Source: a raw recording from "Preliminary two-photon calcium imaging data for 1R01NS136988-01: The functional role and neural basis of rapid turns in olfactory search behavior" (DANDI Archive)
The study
GLNO neurons relay self-motion information through the paired noduli of the fly's central complex to the EPG compass neurons, which track heading. Left and right GLNO neurons are imaged in tethered flying Drosophila during mechanical or visual stimulation simulating rotation at different speeds, to study how mechanosensation contributes to estimating self-rotation during rapid flight turns (saccades).

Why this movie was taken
It is one of many recordings, from a visual yaw motion session with a 3-day-old female (sub-31; R76E11-Gal4 driving GCaMP7f and tdTomato). Left panel: GCaMP7f, brighter when calcium rises. Right panel: tdTomato, an activity-independent reference, same field. The file's channel labels appear swapped, so channels were assigned from their dynamics. The two noduli lie one above the other; which is the fly's left is not stated. The 59.67 s excerpt has 157 frames, each averaging 6 raw frames (about 0.38 s per frame), background-subtracted, smoothed and enlarged 4x. Contrast is fixed but differs between panels; motion and bleaching were not corrected. Stimulus times, wing movements and scale are not given, and the picture may be rotated or mirrored. The excerpt was not chosen for its content and may be uneventful.

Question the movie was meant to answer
Does GLNO calcium in the two noduli change during a flight session with visual yaw motion, and do the two sides change together or differently?

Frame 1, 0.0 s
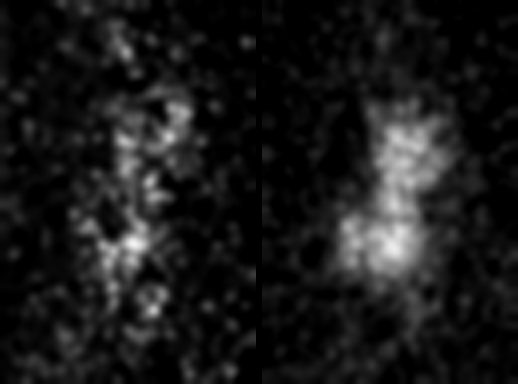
The film shows the axon terminals of GLNO neurons, which fill the fly's paired noduli, two small neuropils of the central complex. In other work, these cells have input arbors in the gall and lateral accessory lobe and boutons in the dorsal nodulus of the same side (PMC6283239), where they synapse onto PEN neurons (PMC9477501), which push the EPG heading signal around the compass. Because each nodulus receives GLNO input tied to one side of the brain, rotation could raise calcium on one side and lower it on the other, whereas a change in flight or arousal might move both together. This session tests that with visual yaw motion, GCaMP7f reporting the calcium that enters as the neurons fire and drives transmitter release.

The tdTomato reference outlines both terminal fields, an upper and a lower one that meet near the midline, so both sides express the transgenes and lie at least partly in the focal plane. GCaMP7f is patchy and, averaged over each terminal field, about equal on the two sides, so GLNO drive looks balanced here. Whether this is the resting level cannot be told from one frame. The patches are mostly photon noise rather than individual active boutons.

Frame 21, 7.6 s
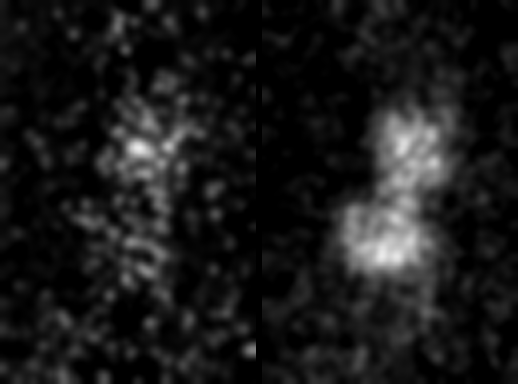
GLNO activity switches from the lower nodulus to the upper. GCaMP7f falls to a low level in the upper terminals by 0.4 s, while the lower ones stay bright and surge at 1.9-2.3 s. Between 2.7 and 3.4 s the balance reverses: the upper terminals rise about threefold as the lower ones dim, and the upper side already leads at 3.1 s. The upper bias then fluctuates rather than declining steadily, with one clear gap at 5.7 s when both sides are dim, and is still present at 7.6 s.

The upper tdTomato panel brightens only about 15% at the switch, far less than the calcium signal, so focus or movement cannot explain it. In other flies of this dataset too, the reference rises slightly on whichever side is active, probably because some GCaMP7f light leaks into it, so such small changes are not good evidence of a focus shift.

Opposite changes fit a signed rotation signal, with one side's GLNO cells excited as the other's drive falls, more than a shared arousal change. A reversal of visual yaw or an attempted turn could cause it, but without stimulus or wing records neither can be assigned. The switch takes under a second, and the gap at 5.7 s suggests that upper drive can pause and resume without the other side taking over.

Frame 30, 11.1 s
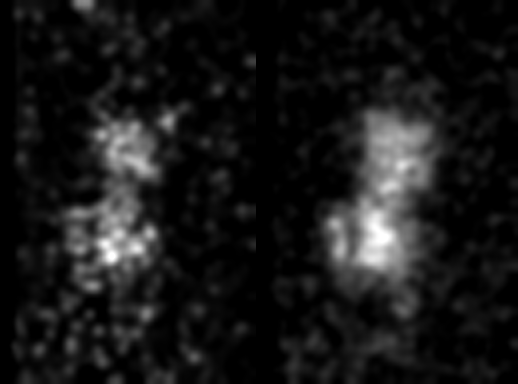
GLNO activity goes from a one-sided state to a shared rise. GCaMP7f in the upper terminals is high at 8.0-8.8 s while the lower ones stay weak. It dips at 9.2 s, recovers at 9.6 s and then runs down, so by 10.3-10.7 s both noduli are dim with little bias. At 11.1 s, within about one frame, both brighten, the lower slightly more strongly.

Because both sides rise together, a pure push-pull rotation signal does not explain this step. A common drive, such as a change in flight or arousal, is one possibility; a brief upper pulse overlapping the start of a lower one within the averaged frame is another.

The tissue jumps sideways at about 10.3 s and is still displaced at 11.1 s, so the brain moved, perhaps as the fly did, roughly 0.8 s before calcium rose. tdTomato brightens by only about a tenth on each side, while GCaMP7f more than doubles, which favours real calcium entry in both. With only one frame so far, persistence is untested.

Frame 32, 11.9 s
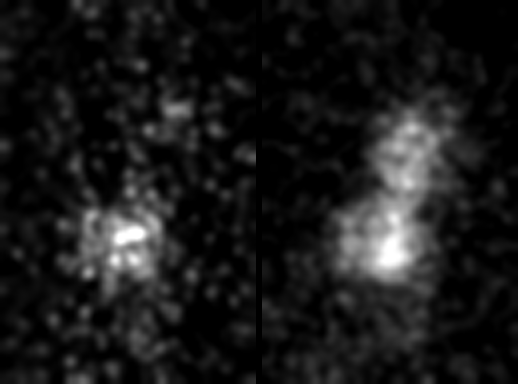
GLNO activity now becomes one-sided again, with the bias toward the lower nodulus. After the shared rise at 11.1 s, GCaMP7f in the upper terminals breaks into faint patches by 11.5 s and is almost lost in the background by 11.9 s, while the lower terminals stay bright and strengthen somewhat. The lower rise therefore persists, which the last note could not test, whereas the shared part was brief.

The tdTomato reference still shows the upper terminals, though narrower and slightly changed in shape, so movement alone is unlikely to explain such a large calcium loss. The lower tdTomato brightens only by several percent, as expected if a little GCaMP7f light leaks into it, so the lower gain at 11.9 s is probably mostly calcium, although its brightest spot may be partly noise.

The bias is opposite to the one that began at 3.1 s, as expected if the rotation signal changed sign. Drive to the upper GLNO cells probably stopped soon after 11.1 s, with calcium clearance and indicator decay spreading the fall over about 0.8 s; in other fly neurons, GCaMP7f signals take about 0.28 s to fall by half (PMC10060165). A visual reversal or an attempted turn could be the cause.

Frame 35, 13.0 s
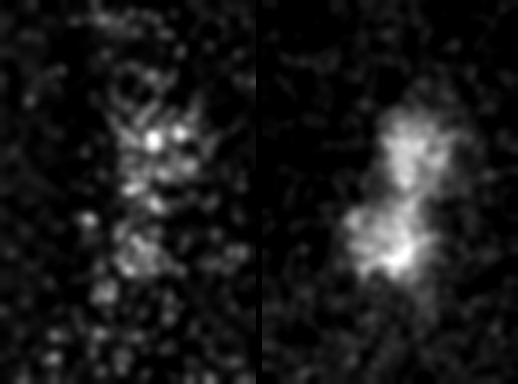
GLNO activity swings back toward the upper nodulus, reversing the bias that began at 11.1 s. Lower GCaMP7f first climbs to a peak at 12.2 s while the lower tdTomato core does not brighten, so this is probably a real calcium rise. The lower terminals dim somewhat by 12.6 s, with the upper ones still near background. Between 12.6 and 13.0 s the lower signal drops sharply and the upper terminals light up in patches.

The lower tdTomato stays bright, so those terminals have not left the focal plane. The upper tdTomato becomes somewhat brighter and more compact, but by about a sixth against a more than twofold calcium rise, so focus does not explain its size.

This second opposite-signed exchange strengthens the case for a signed rotation signal. Lower drive probably weakened before upper drive returned, though noise limits that ordering. Whether visual motion or the fly's own turning reversed is unknown, and the new upper bias rests on one frame.

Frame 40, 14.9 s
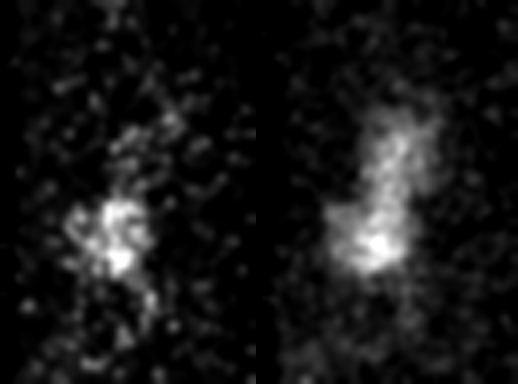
GLNO activity returns to the lower nodulus after a brief episode on the upper side. The upper bias lasts to 13.8 s, so it was more than a one-frame fluctuation, but upper GCaMP7f is already fading. By 14.2 s the upper terminals are near background and the lower ones only faintly brighter. Lower calcium then rises steeply by 14.5 s and stays high at 14.9 s, across much of that terminal field, which suggests shared input to its GLNO axons.

Lower tdTomato was nearly as bright at 13.0-13.8 s, when lower GCaMP7f was weak, and the tissue's clear sideways jump comes at 14.9 s, one frame after the rise, so movement cannot explain it.

Here one side fades before the other climbs, with both low in between. Drive probably passed through a near-zero rotation signal before changing sign, although indicator decay blurs the timing and GCaMP7f poorly reports inhibition below an already dim baseline. The biases so far have lasted from under one second to several, but that cannot separate changing visual motion from the fly's own turns.

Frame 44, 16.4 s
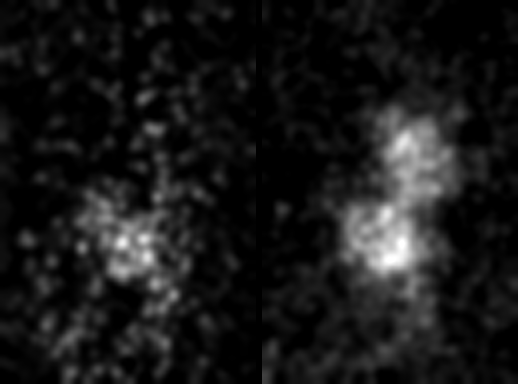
GLNO drive to the lower nodulus is sustained, then weakens without passing to the other side. Lower GCaMP7f stays high, with some flicker, from 14.5 to 16.1 s, probably too long for one short burst and its indicator decay, so these axons probably kept firing. By 16.4 s it has fallen clearly within about one frame, though the lower terminals still exceed the upper ones.

The tdTomato reference separates into two more distinct lobes from 15.7 s, so the tissue or focal plane shifted, yet lower calcium stayed high for two more frames. At 16.4 s the lower tdTomato remains bright, so the fall is probably real. The upper terminals are also clearly present in tdTomato while their GCaMP7f is near background, so their low calcium is not simply lost focus.

A weakening rotation signal would fit, from slowing visual motion or a finished turn. The lower fall does not require an immediate upper rise, but with one dim frame, this could still be the start of another reversal.

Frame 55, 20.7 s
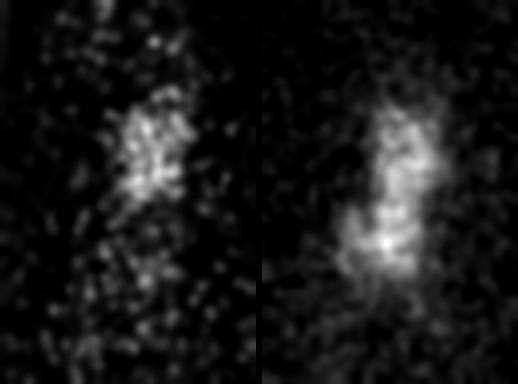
GLNO activity spends about three seconds low and nearly balanced, then swings strongly to the upper nodulus. Lower GCaMP7f loses its lead by 17.2 s, and through 19.9 s both terminal fields stay faint, with small leads that change sides and are no larger than the frame-to-frame flicker. The fall at 16.4 s was therefore a return toward baseline, not the start of an immediate strong reversal. Between 19.9 and 20.7 s the upper terminals brighten across most of their field, while the lower ones remain weak.

The tdTomato lobes merge and shift at 20.7 s, so the tissue moved. Upper tdTomato brightens only slightly and the lower field remains visible, so most of the upper rise is probably calcium entry.

The long quiet period suggests that rotation drive can stay near zero, as during a pause in visual motion or straight flight, rather than alternating continuously. The new drive probably began abruptly, from visual motion or an attempted turn, but its persistence is untested.

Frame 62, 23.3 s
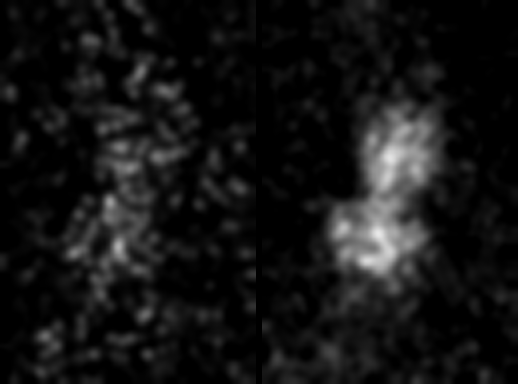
GLNO drive to the upper nodulus holds for about two seconds, then fades until both sides are quiet again. The upper bias is still clear at 21.0-21.8 s, which settles the persistence left open in the last note. Upper GCaMP7f is weaker by 22.2 s, patchy at 22.6 s and close to background by 23.0 s. Upper tdTomato is somewhat dimmer at 23.3 s than at the calcium peak, by less than a fifth, against a more than twofold calcium fall. These terminals remain in view and the loss is mostly real.

The decline is slower than the onset. Firing probably tapered, since indicator decay alone would have cleared most of the signal sooner, as it did around 11.5 s. Slowing visual motion or a turn running down would fit.

Lower terminals never rise strongly. Their slight lead at 23.0-23.3 s is within the flicker, so this again looks like a return to a near-zero rotation signal, now from the upper side, rather than a reversal.

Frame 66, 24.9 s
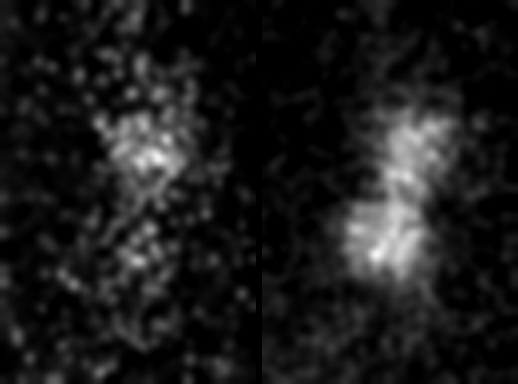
GLNO drive returns to the upper nodulus after only a brief pause, so two successive episodes favour the same side. Both terminal fields are still faint at 23.7 s. Upper GCaMP7f then rises by 24.1 s, is brighter and more continuous at 24.5 s, and remains clearly elevated at 24.9 s. The rise builds over about two frames, which suggests that firing continued or increased after onset, although indicator kinetics also smooth it.

Upper tdTomato does not brighten at 24.1 s, when calcium is already rising, and the tissue barely shifts from 24.1 to 24.9 s, so real calcium entry best explains the change.

The lower terminals show only weak patches within the flicker, and from such a dim baseline any inhibition there would be hard to see. A rotation signal that paused and resumed with the same sign would fit, from interrupted visual motion or repeated attempted turns in one direction. The quiet at 23.0-23.7 s was therefore short, and GLNO activity need not alternate sides after each pause.

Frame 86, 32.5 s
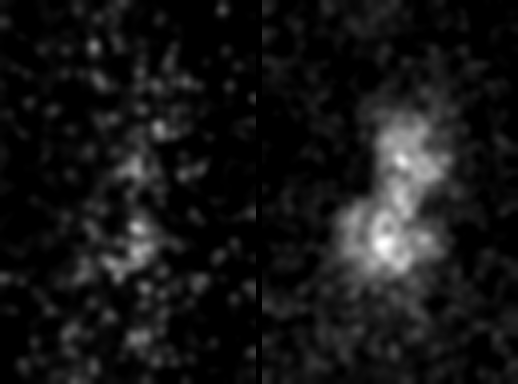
GLNO drive to the upper nodulus continues well beyond 24.9 s, is interrupted at least twice, then ends with both sides quiet. Upper GCaMP7f stays strong to 26.4 s, drops for about one frame at 26.8 s until it barely exceeds the lower side, and is strong again from 27.2 to 28.3 s. At 28.7 s the upper terminals are dimmer and the lower ones slightly brighter, leaving the sides nearly balanced. The upper bias is back at 29.5-29.8 s, weakens unevenly, and is gone by 31.0 s; both fields stay faint to 32.5 s, where the small lower lead is within the flicker.

The tdTomato reference favours the lower nodulus at 28.7 s, so a focus shift may exaggerate that interruption, but upper tdTomato is undiminished at 26.8 s. It also remains clear at 31.4 and 32.5 s, so the final loss is probably a real fall in calcium.

A rotation signal of mostly one sign, repeatedly weakened and then returning toward zero, would fit. Indicator decay cannot sustain the signal this long, so upper GLNO axons probably fired repeatedly, driven by visual motion or attempted turning.

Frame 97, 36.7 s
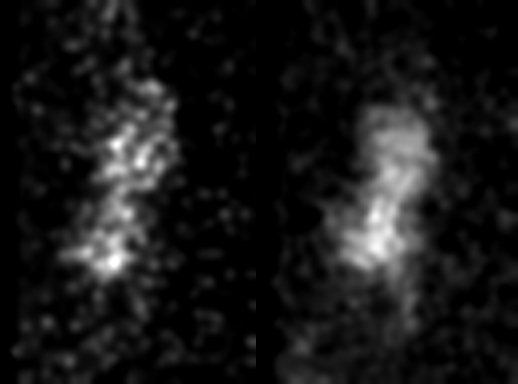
GLNO activity moves from a short upper-side episode, through near quiet, to a lower-side rise that the upper side joins. GCaMP7f in the upper terminals jumps up at 33.3 s, so the quiet at 32.5 s was brief. It is weaker from 33.7 s but still leads at 34.4 s, with moderate signal in the lower terminals. By 35.2-36.0 s both fields are faint and nearly balanced. At 36.3 s the lower terminals brighten while the upper ones remain weak, and one frame later, at 36.7 s, the upper terminals are as bright as the lower.

The tissue jumps sideways at 36.7 s, after the lower rise has begun, so movement did not start it. Upper tdTomato does not brighten as upper GCaMP7f doubles, so focus alone is unlikely to explain the upper gain.

The order matters. At 11.1 s the two sides rose within the same frame; here the lower side leads, so the overlap could be two separately timed signals rather than one shared command. A common drive linked to the fly's movement, such as a change in flight or arousal, could still add the upper pulse, but two cases without wing records cannot establish it. Whether the overlap lasts is untested.

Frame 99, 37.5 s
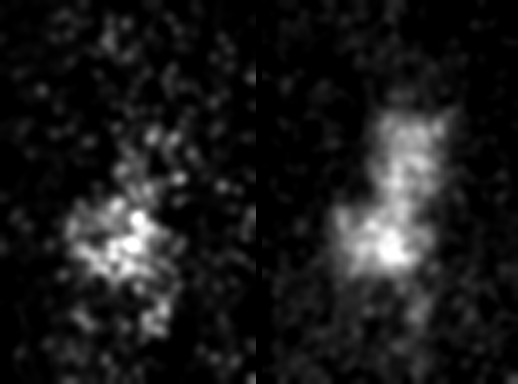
GLNO activity stays with the lower nodulus while the upper contribution proves brief, which answers the question left at 36.7 s. GCaMP7f in the upper terminals has already dropped to loose patches by 37.1 s and is fainter still at 37.5 s, while the lower signal, up since 36.3 s, strengthens and spreads across more of its terminal field.

Upper tdTomato stays clear and even brightens slightly, so the upper loss is mostly a real fall in calcium. Lower tdTomato becomes broader and brighter by about 15%; tissue movement, or a little GCaMP7f light leaking into that channel, could produce this, and movement may add slightly to the lower gain.

The sequence therefore reads as a lower-side episode with a single-frame upper pulse near its start. At 11.1-11.9 s the upper side also dropped out within a frame or two while the lower side continued, but there both had risen together. A rotation signal toward the lower side plus a brief common or upper-side drive would fit both. Alternatively, upper and lower firing may follow each other so quickly that frame averaging and indicator decay make them overlap. Without stimulus or wing records these cannot be separated.

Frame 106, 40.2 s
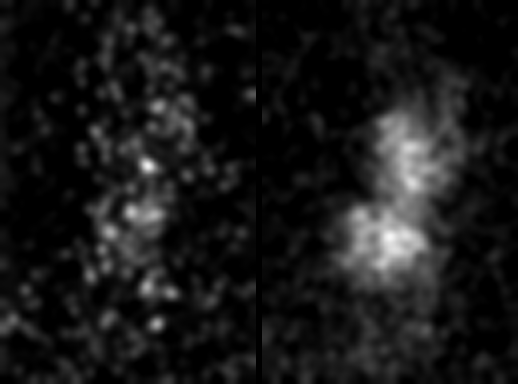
GLNO drive to the lower nodulus peaks and then runs down without passing to the other side. GCaMP7f in the lower terminals is strongest at 37.9 s, drops clearly by 38.3 s and has lost most of its rise by 38.6 s. It then hovers a little above the quiet level, with a modest lower lead at 39.8 s that barely exceeds the flicker, and by 40.2 s both fields are patchy and nearly balanced.

Lower tdTomato also brightens at 37.9 s, so focus or leaked GCaMP7f light may contribute to that peak. It is still bright at 39.0-39.4 s, however, so the loss is mostly a real fall in calcium. Firing probably dropped soon after 37.9 s, since most of the fall takes about 0.8 s, close to what calcium clearance and indicator decay alone allow; weak residual firing could explain the low tail.

The upper terminals stay weak, although tdTomato shows them throughout. The lower episode after 11.1 s gave way to an upper one at 13.0 s; here it ends in near quiet. The overlapping rise therefore does not start a fixed sequence, and a rotation signal returning toward zero fits better, from slowing visual motion or a finished turn.

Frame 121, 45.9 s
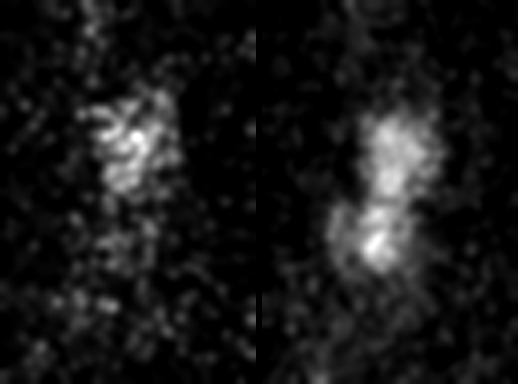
GLNO activity stays low for about three seconds, then passes from a weak upper rise to a lower episode and on to strong upper drive. GCaMP7f is faint on both sides through 43.2 s, with only a modest lower lead at 41.3 s. At 43.6-44.0 s the upper terminals become weakly but more continuously bright. The lower terminals then take over at 44.4-44.8 s, about twice as bright as the upper, and fade by 45.1-45.5 s. By 45.9 s, calcium is high across most of the upper terminal field, while the lower one is weak.

Lower tdTomato is only about a tenth brighter at 44.4-44.8 s than just before, and upper tdTomato changes little, so the lower episode is probably calcium. At 45.9 s the tissue jumps sideways and the lower tdTomato lobe narrows, so focus may contribute to the lower dimness, but upper tdTomato rises far less than upper calcium.

Upper, lower, upper within about two seconds fits a rotation signal changing sign, with a graded size, since the first two episodes are weaker than the last. The jump at 45.9 s accompanies a one-sided rise, so tissue shifts do not single out shared rises. An attempted turn could explain both movement and bias, but visual motion remains possible.

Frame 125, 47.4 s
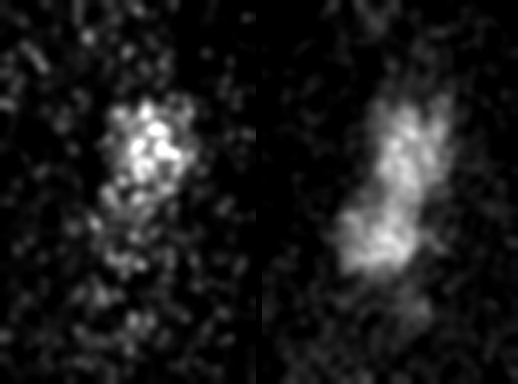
GLNO drive to the upper nodulus holds for at least 1.5 s and may be strengthening. GCaMP7f in the upper terminals stays clearly elevated from 45.9 to 46.7 s, dips slightly at 47.0 s within the flicker, then is at its brightest of this episode at 47.4 s. Indicator decay would have dimmed the signal noticeably by now, so these axons probably kept firing, with perhaps a fresh increase at the end.

The lower terminals stay weak throughout, even at 47.0 s when their tdTomato core is bright. Focus is therefore unlikely to explain their dimness, a possibility I left open at 45.9 s. The tissue shifts and the tdTomato outline changes at 47.4 s, but the upper tdTomato does not brighten to match, so the last gain is probably mostly calcium, though it rests on one frame.

A sustained rotation signal of one sign fits, from continued visual motion or repeated attempted turns in one direction.

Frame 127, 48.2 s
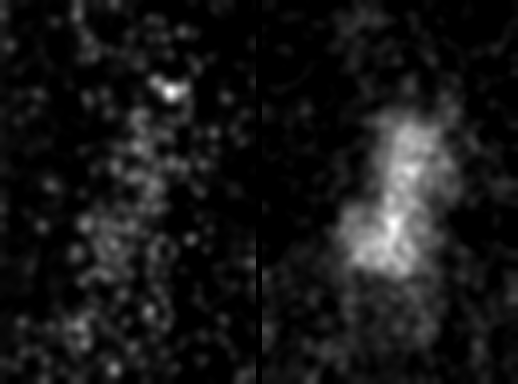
GLNO drive to the upper nodulus stops abruptly, and both sides return to low, nearly balanced activity. GCaMP7f in the upper terminals falls from its 47.4 s peak to scattered patches by 47.8 s and is faint across most of the field by 48.2 s. The gain at 47.4 s was therefore a brief last peak or partly noise, not the start of the lasting increase I suggested.

Upper tdTomato remains clear throughout although the tissue shifts slightly, so the loss is mostly a real fall in calcium. Most of it happens within about 0.8 s, as at 11.1-11.9 s and faster than the taper at 21.4-23.0 s. Firing probably dropped sharply soon after 47.4 s, leaving mainly calcium clearance and indicator decay. One small bright spot at the upper edge at 48.2 s could be a bouton or noise.

The lower terminals stay weak, with no rebound. A rotation signal returning toward zero fits better than a reversal, from stopped visual motion or a finished turn, though a delayed lower rise remains possible.

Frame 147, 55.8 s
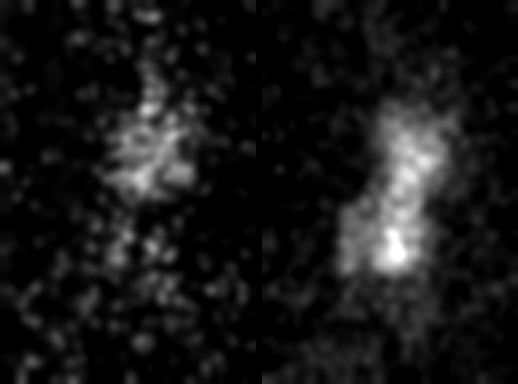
GLNO activity first flickers weakly between sides, then swings strongly to the lower nodulus and back to the upper one. A small lower rise peaks at 49.0 s, within a second of the upper side's fall, and is followed by weak upper activity at 49.3-50.9 s, with one stronger frame at 50.5 s. By 52.0 s the lower terminals are clearly bright while the upper ones are near background, a state that lasts to 52.4 s and still favours the lower side at 52.8 s. By 53.2 s the upper terminals lead. The lower ones stay moderately bright beside them until 53.9 s, when the two sides are nearly equal, and drop only at 54.3 s. The upper lead then persists, with fluctuations, through 55.8 s.

The lower tdTomato core is bright at 53.2 and 55.8 s, so lost focus does not explain the lower fall. Upper tdTomato changes little from 52.0 to 53.2 s, so the upper gain is mostly calcium entry.

The exchange fits a rotation signal changing sign, from visual motion or attempted turns. But the lower signal holds level for about 0.8 s while the upper is high, too long for indicator decay, so both groups of GLNO axons probably fired together for a time. One-sided drive is therefore not a strict rule.

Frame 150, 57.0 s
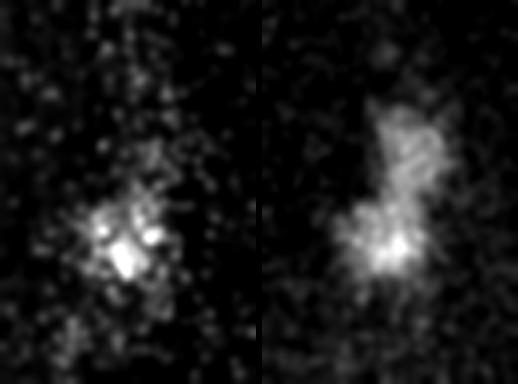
GLNO activity reverses again, from the upper nodulus to the lower, within about 0.8 s. GCaMP7f in the upper terminals is still clearly elevated at 56.2 s, though concentrated in fewer spots, while the lower ones are near their quiet level. By 56.6 s the upper signal has fallen to faint fragments and the lower has only a modest lead. The lower terminals then brighten steeply by 57.0 s, with very bright spots and a weaker rise across the surrounding field.

The lower tdTomato core was at least as bright at 55.8 s, when lower calcium was weak, so focus does not explain the rise. Upper tdTomato is about the same at 56.6 and 57.0 s, and only slightly below its level before the calcium loss.

As at 13.8-14.5 s, one side largely fades before the other peaks. A rotation signal passing quickly through zero would fit, from reversed visual motion or an attempted turn. The bright spots may be the most active boutons or partly noise, and the strong lower peak rests on one frame.

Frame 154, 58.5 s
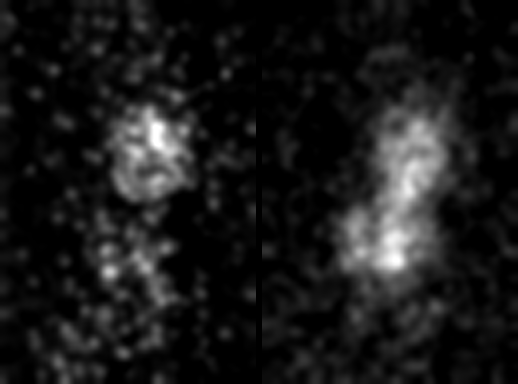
GLNO drive holds on the lower nodulus for roughly a second, then passes to the upper one. GCaMP7f stays high in the lower terminals through 57.8 s, so the reversal at 57.0 s was more than a one-frame peak. The bright spots within them rearrange from frame to frame, so I now think they were mostly noise or movement rather than fixed, highly active boutons. Lower calcium weakens by 58.1 s, when the upper side shows only a few patches. By 58.5 s the upper terminals are bright across most of their field and the lower ones are reduced to fragments.

Upper tdTomato was nearly as bright at 57.8 s, when upper calcium was low, and the lower tdTomato core remains bright at 58.5 s, although the tissue shifts. Focus therefore explains little of the exchange.

Lower drive again probably weakens before upper drive rises abruptly. Two reversals within about two seconds fit a rotation signal that changes sign rapidly, from visual motion or attempted turns, but this last upper rise rests on one frame.

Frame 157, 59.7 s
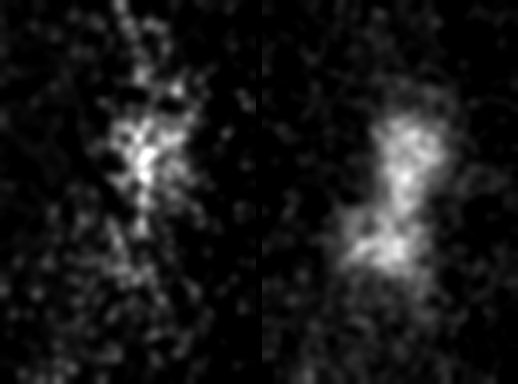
GLNO drive to the upper nodulus holds to the end of the excerpt, so the reversal at 58.5 s was more than a one-frame rise. GCaMP7f stays elevated and nearly level across the upper terminals for about 1.2 s. Earlier falls were largely complete within 0.8 s, so these axons probably kept firing. The brightest spot moves within the field, so the 59.7 s peak is no clear sign of stronger drive.

The lower terminals remain faint and patchy. Their tdTomato dims by less than a tenth while the tissue shifts between frames and stays clearly visible, so their low calcium is not lost focus.

Over this minute, GLNO calcium changes in both noduli, mostly one side at a time, with quiet periods and a few short overlaps, at 11.1, 36.7 and 53.2-53.9 s. That favours a signed rotation signal over a purely common drive. Without stimulus or wing records, visual motion cannot be separated from the fly's attempted turns, nor can active inhibition of the dim side be shown.

